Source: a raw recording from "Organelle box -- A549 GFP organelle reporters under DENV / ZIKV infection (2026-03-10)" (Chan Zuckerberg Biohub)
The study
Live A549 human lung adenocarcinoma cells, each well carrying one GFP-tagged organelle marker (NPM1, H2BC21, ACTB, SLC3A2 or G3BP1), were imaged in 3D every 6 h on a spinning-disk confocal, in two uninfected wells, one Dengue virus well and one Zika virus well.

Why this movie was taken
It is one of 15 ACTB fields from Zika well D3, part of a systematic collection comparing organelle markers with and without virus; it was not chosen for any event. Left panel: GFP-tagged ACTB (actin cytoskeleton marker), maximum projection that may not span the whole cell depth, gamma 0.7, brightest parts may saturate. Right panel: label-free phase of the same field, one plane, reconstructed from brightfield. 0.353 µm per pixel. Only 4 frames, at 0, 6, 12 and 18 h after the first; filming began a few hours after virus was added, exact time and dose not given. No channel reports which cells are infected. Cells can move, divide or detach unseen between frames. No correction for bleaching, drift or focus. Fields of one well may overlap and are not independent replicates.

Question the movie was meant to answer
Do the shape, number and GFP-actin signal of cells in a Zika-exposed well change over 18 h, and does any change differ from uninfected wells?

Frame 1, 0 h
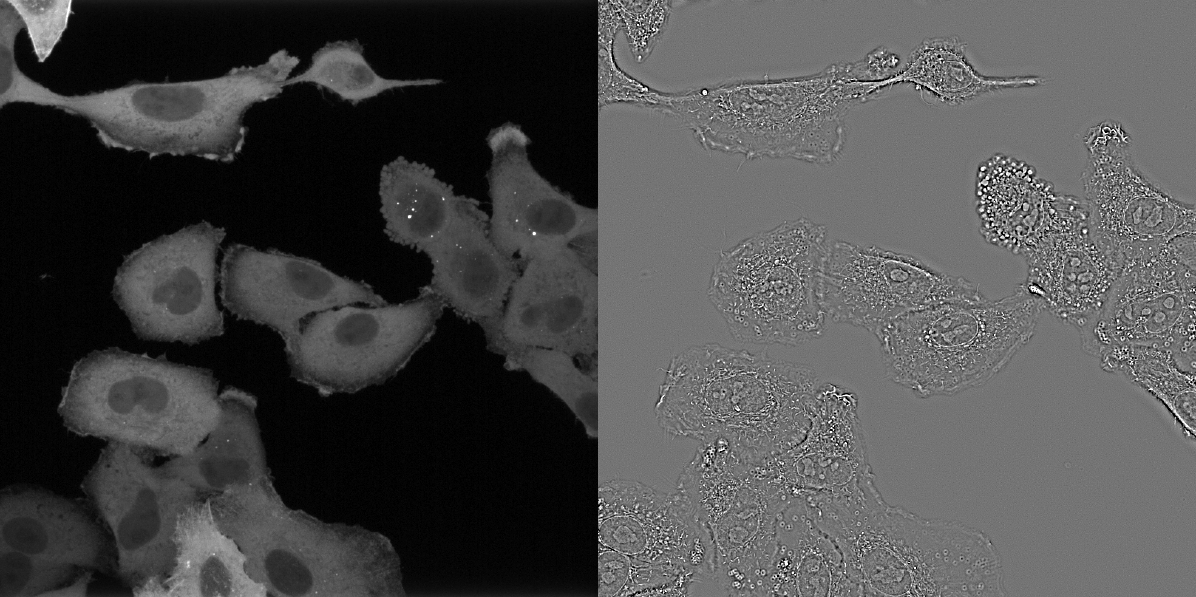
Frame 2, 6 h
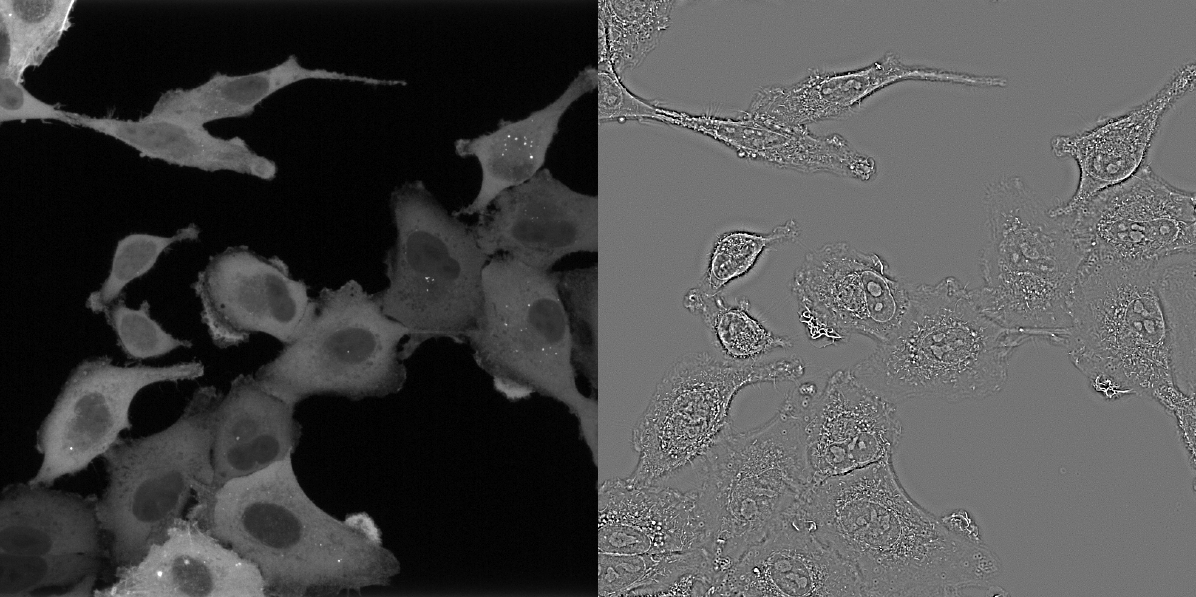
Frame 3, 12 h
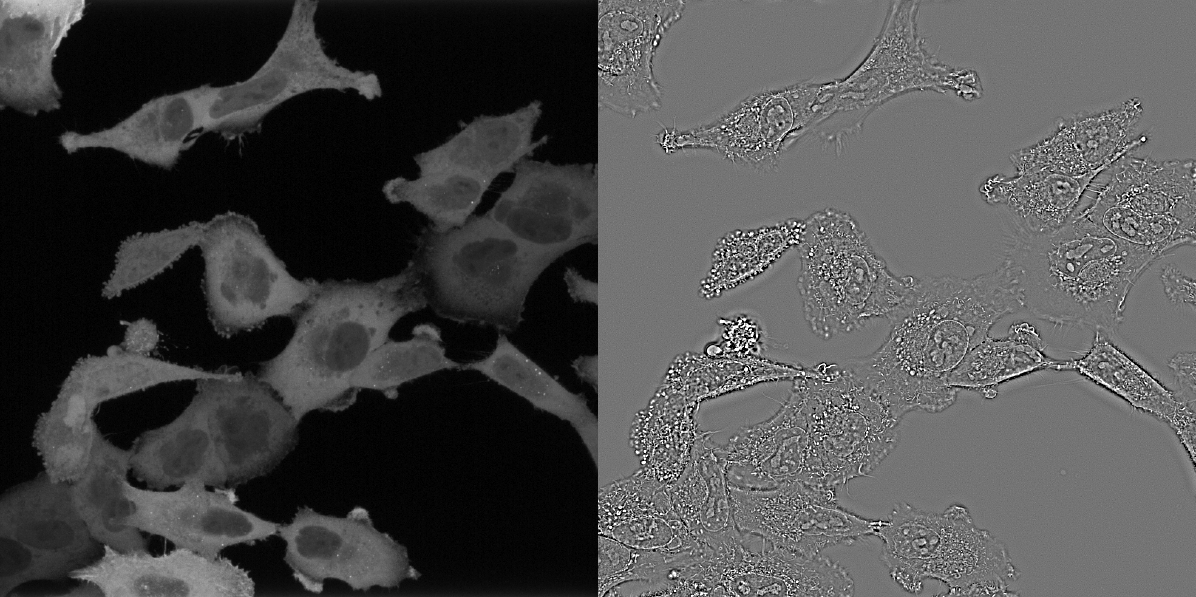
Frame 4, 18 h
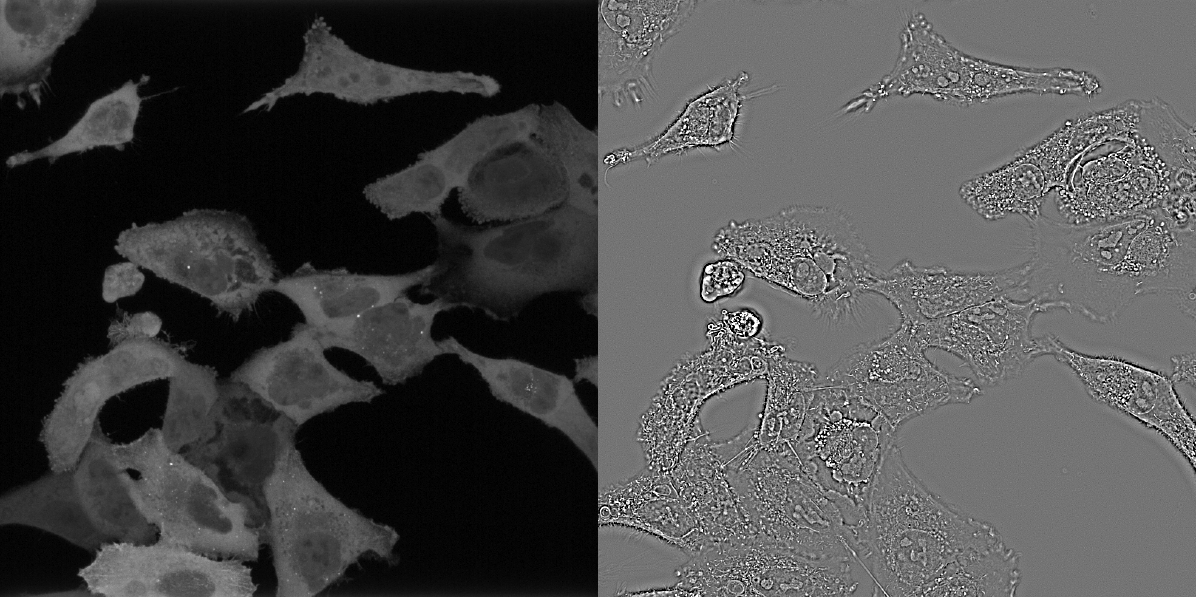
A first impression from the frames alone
Possible two-step perinuclear remodelling: a partly ACTB-poor patch, then sharply bounded compartments. At 6 h a smooth patch about as large as the nucleus lies against it, and its ACTB signal is between that of nucleus and cytoplasm. At 12 h the nucleus is indented around a lobed patch with small satellites. At 18 h irregular compartments, several much darker and sharply edged, crowd the nucleus. Intermediate signal suggests a zone packed with organelles that cytosol still permeates; darker, sharp-edged spaces suggest lumens large enough to exclude cytosol. Zone first and lumens second would fit an ER-rich zone that later swells, as described for Zika, but also general stress. Cell identity across 6 h gaps is likely, not proven.

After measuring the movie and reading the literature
Actin-poor patch by the nucleus, then cavities
In wells given Zika or dengue virus, some lung cells (12 of 132 cell views at 6 and 12 h, against 0 of 59 in two uninfected fields) have a grainy, actin-poor patch beside the nucleus, and 2 Zika-well cells that had it later showed sharp-edged cavities, but whether virus causes the patch or the patch becomes the cavities is untested.

What could not be tested comes first: there is no ER or viral marker, no optical sections, one well per virus, and most patch-bearing cells were not followed forward. Both automatic scores failed to separate infected from uninfected wells (29/151 against 15/91, p=0.73; 62 regions in four infected movies against 25 in two uninfected). The contrast below rests on scoring by eye.

In the index cell at 6 h, a patch beside the nucleus has ACTB at about 0.73 of cytoplasm, the nucleus about 0.42. Phase places it outside a flattened nuclear envelope and shows coarse granules. It is smooth in GFP only. This is best read as crowded membranes that cytosol still enters, though projection can exaggerate an intermediate level. By 12 h the zone is lobed. At 18 h sharp spaces are as dark as or darker than the nucleus. The darkest lie opposite the remaining intermediate region, so this cell does not show the patch itself hollowing out.

A second cell, in ZIKV_4, gives the same order in place: faint zone at 0 h, bounded zone and crescent nucleus by 6-12 h, many compartments at 18 h. The order was thus seen in 2 of 4 vacuolated Zika-well cells. Against a simple conversion, another ZIKV_4 patch cell probably still has only a patch at 18 h, and a dengue cell keeps its patch beside phase-dark droplets.

In shuffled, unlabelled crops, clear patches were 12 of 132 infected-well views at 6-12 h (about 10 cells) and 0 of 59 uninfected; with weak ones 23 against 1. At 18 h it was 8 of 90 against 0 of 58, but 5 of 82 (p=0.08) without cells already zoomed. I had seen all fields, so these p values overstate certainty.

The nearest paper opened, PMC10754076, describes perinuclear ER compartments of 50-300 µm2 in Zika, and similar ones in dengue. Place and size fit; timing fits less well, since they rise from 16 h after infection and the zone here is visible earlier, even faintly at 0 h. A normal organelle zone is the main rival. Late vacuoles are also known (PMC6971992). What is left as new is the order of the two in single living cells, in two cases.

The deciding test is rapid imaging in single sections with an ER-lumen marker, then dsRNA or NS3 staining of the same cells, with a non-viral ER-stress control and independent blind scoring of all fields.

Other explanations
Normal centrosome/Golgi organelle zone in the hollow of a bean-shaped nucleus (25%): favoured by the early timing, by lobed nuclei in uninfected cells and by one weak uninfected patch; against it, 0 clear patches in 117 uninfected object views at 6-18 h.
General stress or death vacuolation unrelated to replication (30% for step 2): few cells, no stress control.
Overlap of cells or thin cytoplasm in z (5% for the 6 h patch; 20% for the right-hand 18 h spaces): an elongated neighbour at 12 h lies where the 18 h cell extends.
Wrong identity at 18 h (15%): 6 h gaps.
Nuclear lobes or micronuclei (10-20% for some satellites): smooth phase, nucleus-like GFP.
Well, density or scorer effect rather than virus (20%): one well per virus, two uninfected fields, denser by 12-18 h than the index field, one scorer who had seen all fields; automatic scores show no well difference.

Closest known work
Nearest: PMC10754076 (opened): Zika concentrates ER in perinuclear main replication compartments of 50-300 µm2, rising from 16 h after infection; dengue too. Same place, size and viruses. Differs: ER reporter (live series in HeLa), later timing, no cavities in the passages read.
PMC13517270 (opened): toroidal Zika compartment with ER and Golgi next to the nucleus; immunofluorescence, other cells.
PMC6971992 (opened): review of ER-derived vacuoles and paraptosis-like death seen by time-lapse and EM, citing Monel et al. 2017 (PMC5470047, tried, not in the open collection). Same as the late step; no ACTB-poor zone before it in the passages read.
PMC9555206 (opened): Zika-induced vacuoles in neural progenitors by EM.
PMC10766649 (opened): Zika moves F-actin to the perinuclear region at 24 h (Huh7), opposite in direction to a local ACTB loss, though F-actin and mostly diffuse ACTB-GFP are different measures.
PMC8435300 (abstract only): viral factories of deranged ER in glioblastoma cells.
Left as new: the order of the two appearances in 2 single A549 cells, read from ACTB and phase without ER or viral label.

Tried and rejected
Patch as a second nucleus: rejected, it lies outside the envelope seen in phase. Automatic detectors: no useful separation of wells, although a check finds the index patch; they also catch gradients and cell overlaps. Patch hollowing out into the darkest spaces in the index cell: not supported, they lie on the other side of the nucleus. Zika specificity: rejected, since the one dengue movie has comparable rates (3/45 and 4/36 against Zika 9/87 and 4/54); my earlier wording 'as often or more' was too strong. Two last literature searches were refused for quota.

